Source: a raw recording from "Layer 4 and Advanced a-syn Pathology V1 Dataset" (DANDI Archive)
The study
Alpha-synuclein preformed fibrils, which seed Lewy-like aggregates, were injected into mouse primary visual cortex (V1). Neuronal calcium was imaged there in vivo, in layer 4 at 3-6 months and in another mouse line at an advanced stage.

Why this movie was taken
It is one recording of many, collected to follow V1 activity after injection; it was not chosen for what it shows. Live Scnn1a-Cre:GCaMP8s mouse 1807, 3 months after injection, V1, 300 um deep; fibril or control is not stated. Two-photon imaging of GCaMP8s, targeted mainly to layer 4 excitatory neurons; it brightens when they fire and does not label aggregates. The run is labelled DG (read as drifting gratings); stimulus times are not stored. Left: fluorescence, fixed contrast. Right: same field, rise above each pixel's 30th percentile in this clip, 0% (black) to +69% (white); decreases are not shown, fine speckle is noise and embossed edges are motion. Imaged at 10 Hz, 4 raw frames averaged per frame (0.4 s), 150 frames, 0-59.6 s; excerpt of raw frames 584-1183 of 1500. Rigidly aligned, smoothed; bleaching uncorrected. Scale not recorded; the view may be rotated or mirrored.

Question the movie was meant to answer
Which cells or regions, if any, change in GCaMP8s fluorescence during the visual stimulation run, when, and are changes local or shared?

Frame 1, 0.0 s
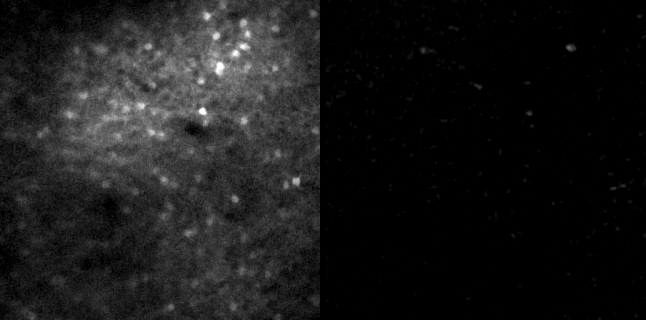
Layer 4 excitatory neurons of mouse V1 are the main cells labelled here. In V1 generally, they receive visual input from the thalamus along with dense input from one another, and pass it on to the upper layers. When such a cell fires, calcium enters through voltage-gated channels and binds GCaMP8s, which brightens quickly and fades over a few hundred milliseconds or longer as calcium is cleared. Drifting gratings normally drive each cell best at its preferred orientation and receptive-field position, so responses can be sparse or shared. The wider study asks whether seeded alpha-synuclein changes this activity; this mouse's treatment is not stated, and aggregates are unlabelled.

At this moment the population is mostly near its own baseline. Only one soma, in the cluster of bright cells, stands clearly above its baseline, with a weaker rise in the very bright cell beside the dark gap; the remaining faint specks are within noise or slight motion. The many other bright somata are therefore not necessarily firing: steady brightness can reflect indicator level, resting calcium or optics. The diffuse glow between somata probably comes from labelled dendrites and axons plus out-of-focus light, and the dark gap is probably a blood vessel. Whether a grating is on now is unknown.

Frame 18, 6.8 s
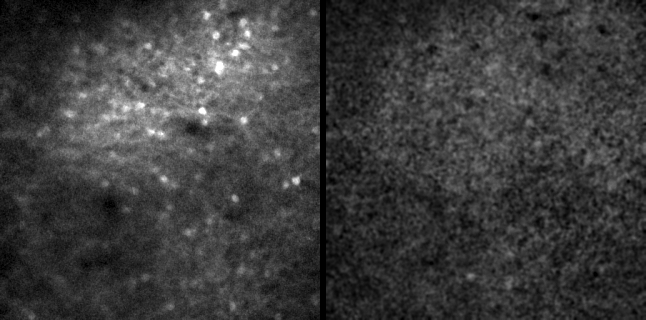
The labelled network brightens as a whole several times, with brief signals from single cells on top. The glow between somata rises at 2.0 s, dips at 2.4 s, is widespread at 2.8 to 3.2 s and collapses within one frame by 3.6 s. A weaker rise at 4.4 s fades to the floor by 6.0 s, and the glow returns more strongly now, especially in the densely labelled upper territory. This could be shared input activating many dendrites and axons together, through a grating or through arousal or movement. The cells stay in register during these rises, so sideways movement does not explain them, though out-of-focus light may carry part of them. Some cluster somata stay dark on the rise map, as bright cells can when the added glow is a small percentage of their own signal.

The clearest local event is one soma below the presumed vessel: it is already raised at 2.0 s, peaks at 3.2 s and is near baseline by 4.4 s, fitting a short series of spikes followed by calcium clearance. A bright-cluster soma rises beside it in time, at 2.8 to 3.2 s, and a soma far below the vessel peaks alone at 5.2 s. Few cells therefore stand out above the shared change, and grating tuning cannot be inferred.

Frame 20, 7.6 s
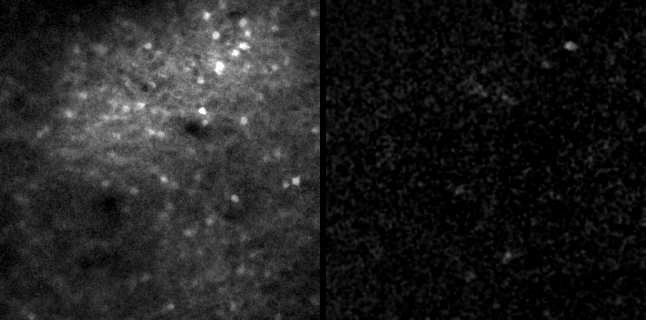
The shared rise ends here, leaving a few individually active cells. The diffuse glow from labelled dendrites and axons is still elevated at 7.2 s, though weaker than at 6.8 s, and is almost at baseline by 7.6 s. Such a steep fall could reflect synchronized input stopping and calcium being cleared. The cells stay in register through it, which makes tissue movement an unlikely main cause; somata that looked dark against the raised glow simply stop standing out once it is gone.

One soma in the bright cluster behaves differently: it is not distinct at 6.8 s, brightens by 7.2 s and stays high at 7.6 s while its surroundings darken. That independence fits a burst of spikes in this cell, beginning as the shared signal wanes. It is the same cluster soma that rose at 2.8 s, about 4.4 s earlier. A soma far below the presumed vessel also keeps a weaker rise throughout, while the brightest cluster cell shows only a faint one. Whether a grating drove any of them remains unknown.

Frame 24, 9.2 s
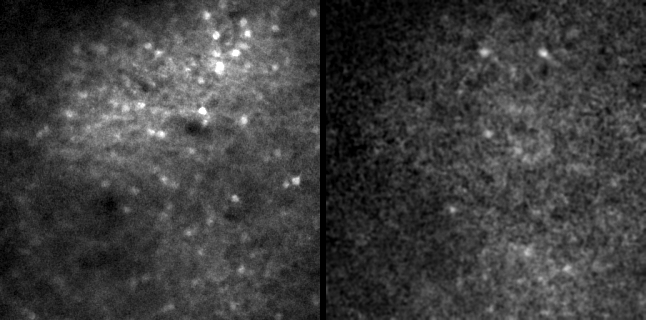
The network falls quiet, then enters another shared rise, with several individual cells standing out. By 8.0 s the soma that had been active in the bright cluster is no longer elevated, as expected if its spiking stopped and calcium was cleared. The diffuse glow then returns: faintly at 8.4 s, mainly in the upper territory at 8.8 s, and abruptly across most of the field at 9.2 s.

Two upper somata, one inside the cluster, are faintly up at 8.8 s and clear at 9.2 s; others join beside and below the presumed vessel. They are different cells from the one active at 7.6 s, so the active subset changes, probably through spiking during common input. The brightest cluster cell again shows little rise.

A grating or arousal could supply that input. Between 8.8 and 9.2 s essentially every measurable soma gains some light rather than some gaining and others losing, which fits common input, with out-of-focus glow added to each cell, better than a change of focus.

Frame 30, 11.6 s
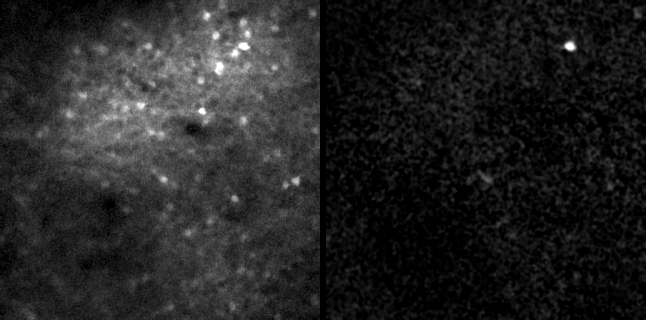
The shared rise peaks and dies away, and then one layer 4 neuron fires strongly on its own. The diffuse glow spreads to nearly the whole field by 10.0 s, wanes through 10.8 s and is close to baseline by 11.6 s. During it, the soma beside the presumed vessel stays elevated to 10.0 s, and another below and to its side peaks at 10.0 s and fades by 10.8 s, so cells join the shared rise at different times.

As the glow falls, a bright-cluster soma, at most faintly up at 10.4 s, is strong at 10.8 s, saturates the rise map by 11.2 s and stays high at 11.6 s. It is the same soma that was active at 2.8 and 7.2 s. Thin streaks around it at 11.2 s are probably its dendrites, filled with calcium by back-propagating spikes. Its neighbours stay quiet, so sustained spiking fits better than motion. Its three rises so far lie about 4.4 s apart, each starting during a shared rise and outlasting it. That spacing could come from repeated gratings, but three events are few and stimulus drive remains unknown.

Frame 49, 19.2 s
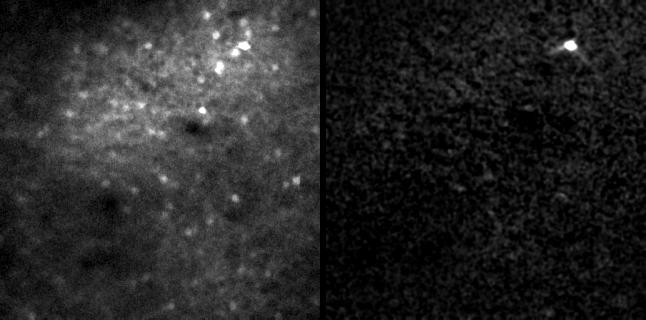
The layer 4 population passes activity between different small groups of cells, and the bright-cluster neuron that fired at 11.6 s ends the interval firing strongly again. It has returned to baseline by 12.8 s and shows only a small rise at 14.8 s. It then climbs from 18.4 s, during a field-wide shared rise, and saturates the rise map at 19.2 s as that rise collapses. Tapered streaks again extend from the soma, supporting calcium-filled dendrites. Counting the small rise at 14.8 s, its events stay 3 to 4.5 s apart, as a repeating grating could produce; spontaneous bursting could too.

In between, a shared rise starts at 14.0 s in the sparsely labelled lower territory, evens out by 14.4 s and is nearly gone by 15.2 s. The very bright cell beside the presumed vessel, briefly up at 12.8 to 13.2 s, then fires for longer: it peaks at 16.0 s, stays high to 17.6 s and fades by 18.4 s. It is a different cell from the one beside the vessel at 9.6 s. A lower soma joins at 16.8 s and stays up to 18.8 s. This staggered order argues against one common movement as the sole cause. At 19.2 s, crescent edges on that lower soma suggest a slight tissue shift, not firing.

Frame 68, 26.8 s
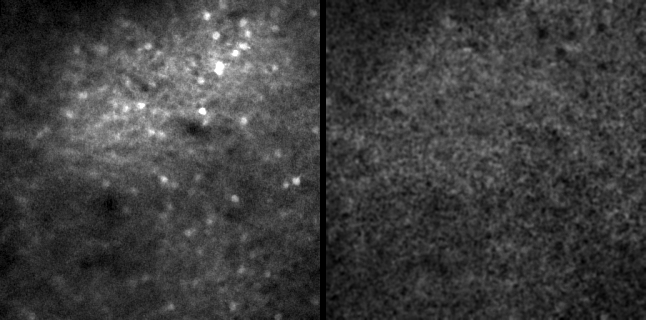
The layer 4 network moves from firing in single cells to a shared rise with almost no distinct somata. The bright-cluster neuron is back near baseline by 20.4 s, then fires again, more weakly, at 23.2 to 23.6 s as a modest shared rise ends. It is quiet by 24.4 s. Other cells take turns: a soma at the cluster's outer edge at 20.0 s and the very bright cell beside the presumed vessel at 22.0 s. A soma below and to one side of the vessel joins at 23.2 s, peaks sharply at 23.6 s and is still up at 26.0 s, although the glow around it is low, so its spiking outlasts the common input.

By 26.8 s the glow covers nearly the whole field, strongest over densely labelled tissue, and that soma no longer stands out. Cluster somata appear as dark holes, so they gain proportionally less than the surroundings. Distributed activity in dendrites and axons, or out-of-focus cells, could explain this. The main shared rises peak near 10.0, 14.4, 18.4, 23.2 and 26.8 s, and the bright-cluster neuron fired near 7.2, 11.6, 19.2 and 23.2 s, all about 4 s or 8 s apart. Such regularity hints at repeated gratings.

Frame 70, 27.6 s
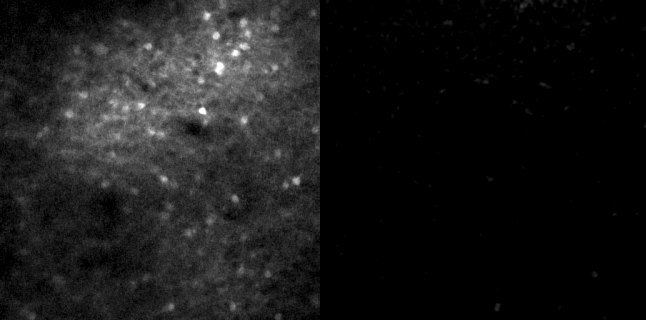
The layer 4 network loses its shared signal within 0.8 s and drops into a quiet state. The glow from labelled dendrites and axons fades first in the sparsely labelled lower territory, lingers over the densely labelled upper territory at 27.2 s, and is gone by 27.6 s, a loss of about a fifth of the field's fluorescence. Common input ending, followed by calcium clearance, could produce a fall this fast with GCaMP8s. No soma clearly outlasts it; the few faint specks left are too weak to call firing.

The near-blank rise map does not mean the network has been pushed below rest. Its reference is each place's 30th percentile, so the quietest frames always lie under it, and the field has returned to nearly the level it held at 0.0, 6.0 and 24.0 s. This common floor is probably the resting state between inputs, so suppression need not be invoked. All measurable somata dim along with their surroundings, so loss of shared signal fits better than a focus change, which should brighten some cells as others fade.

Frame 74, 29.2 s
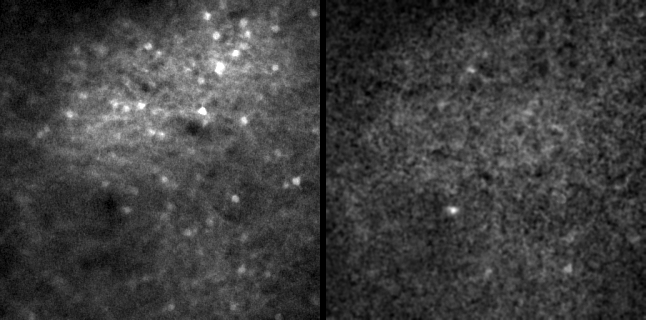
The layer 4 population stays quiet for about 0.8 s, then enters another shared rise after a few cells have become active. At 28.4 s, with the surrounding dendrites and axons still below baseline, the very bright cell beside the presumed vessel and a soma in the row to its side rise weakly. Early firing could explain this, but the row soma also becomes sharper, so a small focus change remains possible.

Glow returns at 28.8 s, mainly in the middle and lower territory, and covers most of the field by 29.2 s, probably as common input restarts. A soma far below the vessel is up in both frames. Another, beside the dark gap in the lower territory, is not distinct at 28.8 s but is the strongest local signal at 29.2 s, fitting a sudden spike burst. The rise begins roughly 2 s after the last shared peak, which neither establishes nor excludes grating timing.

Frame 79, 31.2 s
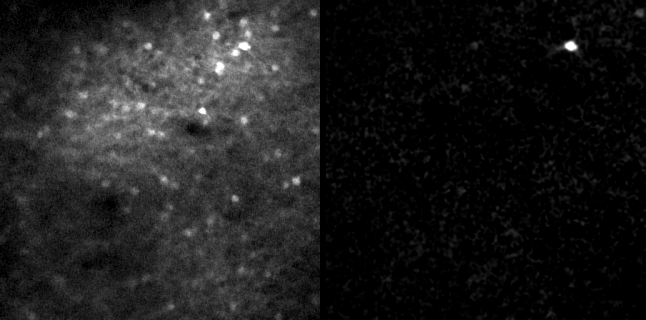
The layer 4 network passes from shared activity to one neuron firing hard in an otherwise silent field. The burst of the soma beside the lower dark gap is brief, about half faded by 29.6 s and mostly gone by 30.0 s. The shared glow wanes a little too, while two somata at the far upper edge rise clearly at 30.0 s, so the active subset changes. Glow then strengthens again at 30.4 s, mainly over the densely labelled upper territory.

During that second rise a bright-cluster soma begins to brighten. It climbs steeply by 30.8 s and saturates the rise map at 31.2 s, with a tapered process, probably a calcium-filled dendrite, as its surroundings return to baseline. It is the same soma, in the same place, that fired at 7.2, 11.6, 19.2 and 23.2 s. A focus change could hardly produce this isolated growth. Spiking that outlasts common input fits, perhaps because this cell prefers a later phase of the drive than its neighbours. The burst times are separated by about 4 or 8 s, which suits recurring gratings that do not drive the cell on every cycle, although the stimulus itself is not recorded.

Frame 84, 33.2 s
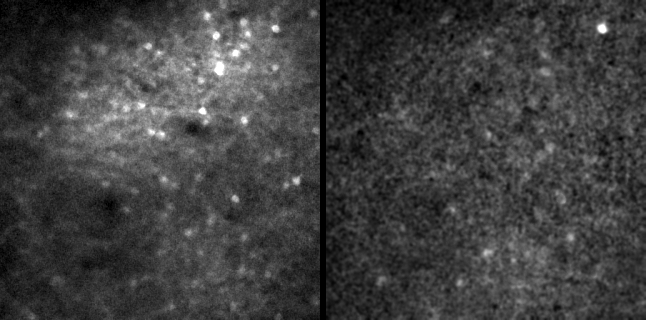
The layer 4 network hands activity from one strongly firing neuron to another through a near-silent gap, as a new shared rise builds. The bright-cluster neuron shrinks on the rise map by 31.6 s and is barely distinct by 32.0 s, fitting the end of its spiking and clearance of its calcium. Most of the field is then near its resting floor.

Glow returns at 32.4 s in the lower territory while the densely labelled upper territory stays dark, then covers nearly the whole field by 32.8 to 33.2 s. The lower territory also led at 14.0 s, so input probably reaches or recruits the two groups at slightly different times. A soma at the cluster's outer edge stays only modestly raised from 32.0 to 32.8 s, then nearly saturates at 33.2 s, fitting a sudden spike burst during common input. Lower somata change more weakly: two fade after 32.8 s as others strengthen. A different preferred grating could have selected the new cell, but this is a guess.

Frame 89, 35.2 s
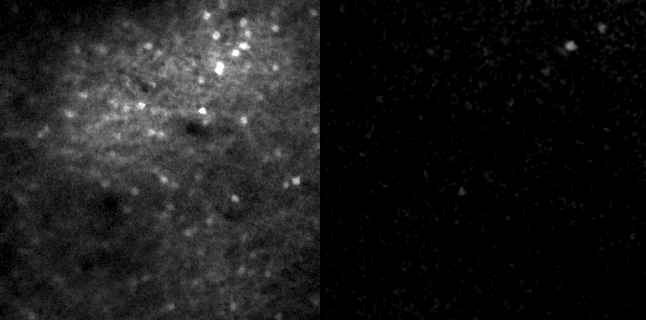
The layer 4 network again lets its shared activity collapse while one bright-cluster neuron fires. The outer-edge soma dims from 33.6 s and is less than half as strong by 34.0 s, fitting a brief burst followed by calcium clearance. Lower somata fade over the same frames, as the glow shifts toward the densely labelled territory and peaks there around 34.0 s.

A bright-cluster soma is faintly up at 34.4 s, saturates the rise map at 34.8 s and is already declining at 35.2 s. It is the neuron that fired at 31.2 s, which puts its bursts about 3.6 s apart. At both times it peaks as the glow falls, so delayed input or a later phase of a repeating stimulus could drive it; this remains a guess.

By 35.2 s nearly the whole field has returned toward its resting floor, yet the outer-edge soma and one small lower soma keep weak rises, so single cells can stay active without the shared signal.

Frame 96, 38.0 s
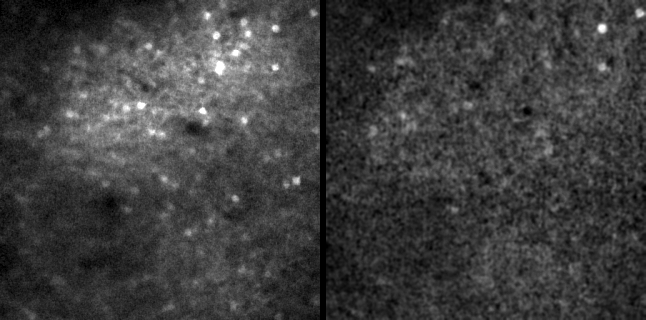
The layer 4 network falls silent, regains its shared signal within one frame, and then recruits a small group of cells at the edge of the bright cluster. By 35.6 s the bright-cluster neuron and the small lower soma are back near baseline. Glow covers the field at 36.0 s with no strong soma, which fits input filling dendrites and axons before many spikes occur. Nearly all somata gain light together in that frame, so a focus shift is an unlikely cause. By 36.4 to 36.8 s the glow favours the lower territory, then returns to the upper territory from 37.6 s.

The outer-edge soma, the one that burst at 33.2 s, is raised by 36.8 s, strengthens from 37.6 s and saturates at 38.0 s. Two neighbours join at 38.0 s while the bright-cluster neuron stays quiet. Different stimulus preferences could explain this exchange, but that is a guess. The very bright cell beside the presumed vessel becomes a dark hole, so it does not share the rise. It fired clearly at 16.0 and 22.0 s, so it can respond but is not driven now.

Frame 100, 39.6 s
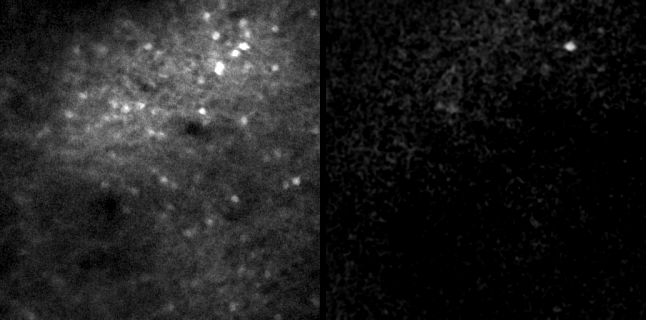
The layer 4 network again swaps one active cell for another as its shared signal collapses. The outer-edge soma and its neighbours dim sharply by 38.4 s and are weak by 38.8 s, fitting a brief burst and calcium clearance. The bright-cluster neuron, quiet at 38.4 s, brightens at 38.8 s, saturates the rise map at 39.2 s and is still high at 39.6 s. Meanwhile the glow drains from the lower territory first and lingers weakly in the densely labelled tissue, where one or two somata rise faintly.

This neuron has now peaked near 31.2, 34.8 and 39.2 s, each time as the glow falls. Its earlier bursts at 7.2, 11.6, 19.2 and 23.2 s fall close to the same 4 s grid, with weak or skipped cycles between, strengthening the case for a repeating grating whose direction or phase selects cells; an internal rhythm remains possible. The outer-edge group peaked about 1.2 s before this neuron at 38.0 s and about 1.6 s before it at 33.2 s, so the two occupy different phases of the cycle.

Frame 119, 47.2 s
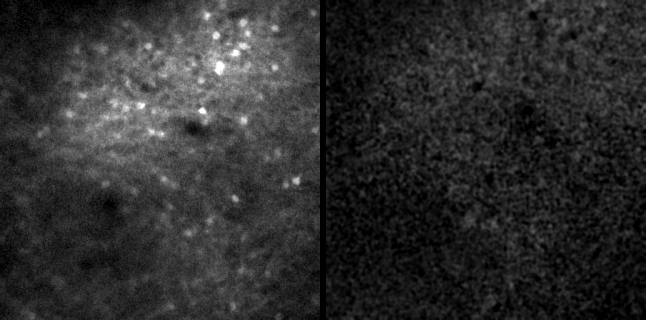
The layer 4 network repeats its sequence of shared input followed by the bright-cluster neuron's burst, then enters another shared rise in which that neuron stays silent. The neuron and most of the field are quiet at 40.8 s. By 42.0 s the glow of dendrites and axons has returned while a soma at the cluster's outer side and a lower soma rise; the outer one is a neighbour of the cell that burst at 33.2 and 38.0 s, which stays quiet this time. At 43.2 s the glow has collapsed, and the bright-cluster neuron nearly saturates the rise map with a thin process, probably a calcium-filled dendrite. This is 4.0 s after its last peak, in keeping with a recurring grating or rhythm.

A brief glow at 44.4 s is followed by a larger one that grows from 45.6 s, first in the lower territory. A soma beside the presumed vessel fires from 45.2 to 46.4 s, and somata below it join before fading by 47.2 s. At 47.2 s, when a further burst would be due, the recurring neuron shows almost no rise. Bright somata again form dark holes, including the cell beside the vessel; weak drive or a high baseline could explain this.

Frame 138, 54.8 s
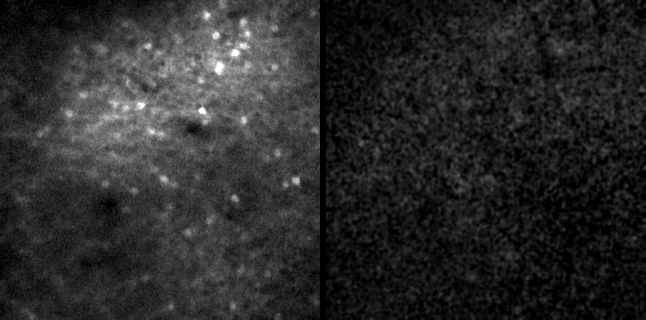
The layer 4 network goes through another near-silent phase, a strong shared rise with a burst in one bright-cluster neuron, and then another silence. At 48.4 s most of the field is near its resting floor, yet one soma far below the presumed vessel is strongly raised. It lasts little more than one frame, fitting a brief spike burst outside the shared input.

Glow from dendrites and axons is weak at 49.6 s and widespread at 50.0 s, when a soma beside the vessel and one far below fire. The recurring cluster neuron then rises at 50.4 s, saturates the rise map from 50.8 to 51.6 s and has largely faded by 52.4 s. This is about 8 s after its last burst, and no burst came between, so it skipped one 4 s cycle. It fires while the glow is still high over the densely labelled territory, so its burst does not depend on the fall of the shared signal. Edge artefacts at 51.2 to 52.8 s show a real tissue shift, but cannot explain so isolated a signal.

The field is silent at 53.2 to 53.6 s, no lower than in earlier quiet gaps, and a modest glow returns at 54.8 s without distinct somata.

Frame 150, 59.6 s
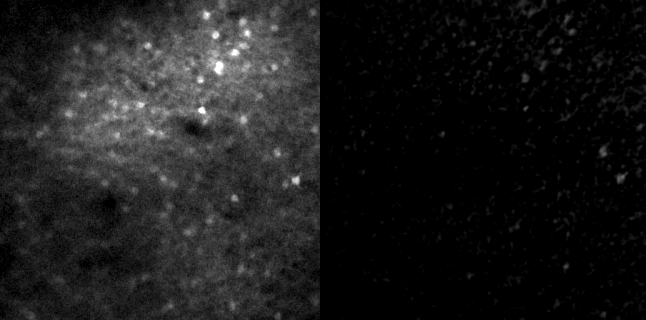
The layer 4 network gives one more burst in the recurring bright-cluster neuron, then completes a last shared rise and collapse. As the modest glow fades, this neuron peaks at 55.2 s with a smaller spot beside it, weaker than its largest bursts, and is gone by 56.0 s. That is about 4.0 s after its burst at 51.2 s, so the rhythm holds here. It shows no rise at 59.2 s, when another would be due, so it still misses cycles.

Shared signal returns abruptly at 56.8 s, when the outer-edge soma and several others brighten, stays up through 58.4 s, peaks at 58.8 s over the densely labelled territory, and collapses by 59.6 s. Edge-like artefacts accompany this rise from about 57 s, and the tissue has shifted slightly, so the weak signals in small somata here, including those left at 59.6 s, are less certain than earlier ones.

Across the clip, shared rises recur, while strong signals belong to few cells. The steady 4 s spacing suggests an external drive such as a repeating grating, but without stimulus times or treatment, neither grating tuning nor an alpha-synuclein effect can be inferred.

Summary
Layer 4 excitatory neurons of mouse V1 generally receive thalamic input along with input from one another. Spiking lets calcium in, and GCaMP8s reports it. Here the population alternated between shared rises and near-silence, while a few somata fired strongly. Shared glow, probably from dendrites, axons and out-of-focus cells, was prominent near 3, 6.8, 9.2-10.0, 14.4, 18.4, 26.8, 29.2-30.4, 33.2-34.0, 38.0, 42.0, 51.2 and 58.8 s, and often collapsed within about a second.

One bright-cluster neuron, the same cell each time by position, fired strongly near 11.6, 19.2, 31.2, 34.8, 39.2, 43.2 and 51.2 s and more weakly near 2.8, 7.2, 23.2 and 55.2 s. Around 14.8, 26.8, 47.2 and 59.2 s it was weak or silent. Thin streaks beside it were probably calcium-filled dendrites. Other cells took turns: the very bright cell beside the presumed vessel at 16.0 s, one below the vessel at 3.2 and 23.6 s, one beside the lower dark gap at 29.2 s, and an outer-edge cluster soma at 33.2 and 38.0 s. Many bright somata changed little. By 59.6 s most of the field was again at its resting floor.

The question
The movie answers this partly. It shows clearly that changes are both local and shared. The isolated soma at 11.6 s is the best local example; at 29.2 and 38.0 s, distinct somata stand above a field-wide rise. Quiet fields at 0.0 and 59.6 s give the contrast. The shared rises tend to begin slightly earlier in the sparsely labelled lower territory and linger in the densely labelled upper one.

Both the shared glow and the bright-cluster neuron repeat at about 4.0 s. A 4 s component also appears in four of five other runs of this dataset, including two from other mice, so an external drive, most likely the stimulus cycle, is a better explanation than a private rhythm of this network. Which grating was shown when is still unknown, so tuning cannot be judged.

The shared signal does not follow measured tissue shifts, and every measurable soma brightens with it. In layer 2/3, grating responses of this diffuse kind are strong and coherent over at least 200 um [PMC5519560]. Yet the presumed vessel brightens too, so part of the glow is out-of-focus light. Real tissue shifts occur near 19.6, 23-24, 52 and 57-59.6 s. Without treatment identity or an identified control, no alpha-synuclein effect can be judged.

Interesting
1. The bright-cluster neuron fires on a 4 s grid, skipping or weakening on some cycles, usually as the shared glow falls. I am confident that it recurs and of the spacing, fairly confident that the pacing is external, and unsure why cycles are skipped; grating direction is one guess. Test: align all 1500 raw frames to stimulus times and compare with grey-screen recordings.

2. Cells seem to occupy different phases of the 4 s cycle: the outer-edge soma and several others tend to peak before the shared glow, the bright-cluster neuron about 1 s after it. This could reflect grating onset against offset, or drift phase. Confidence is moderate for that neuron and low for cells with few events. Test: average each cell's response over many known stimulus cycles.

3. Several persistently bright somata, including the cell beside the presumed vessel, often rise proportionally less than their surroundings, becoming dark holes (38.0 s). That cell nevertheless fires clearly at 16.0 and 22.0 s, so it is not inert. High resting calcium, high indicator levels or selective drive could explain the holes. The pattern is clear, the cause is not. Test: measure resting calcium by lifetime imaging with a suitable indicator, then stain the same cells for indicator and phosphorylated alpha-synuclein.

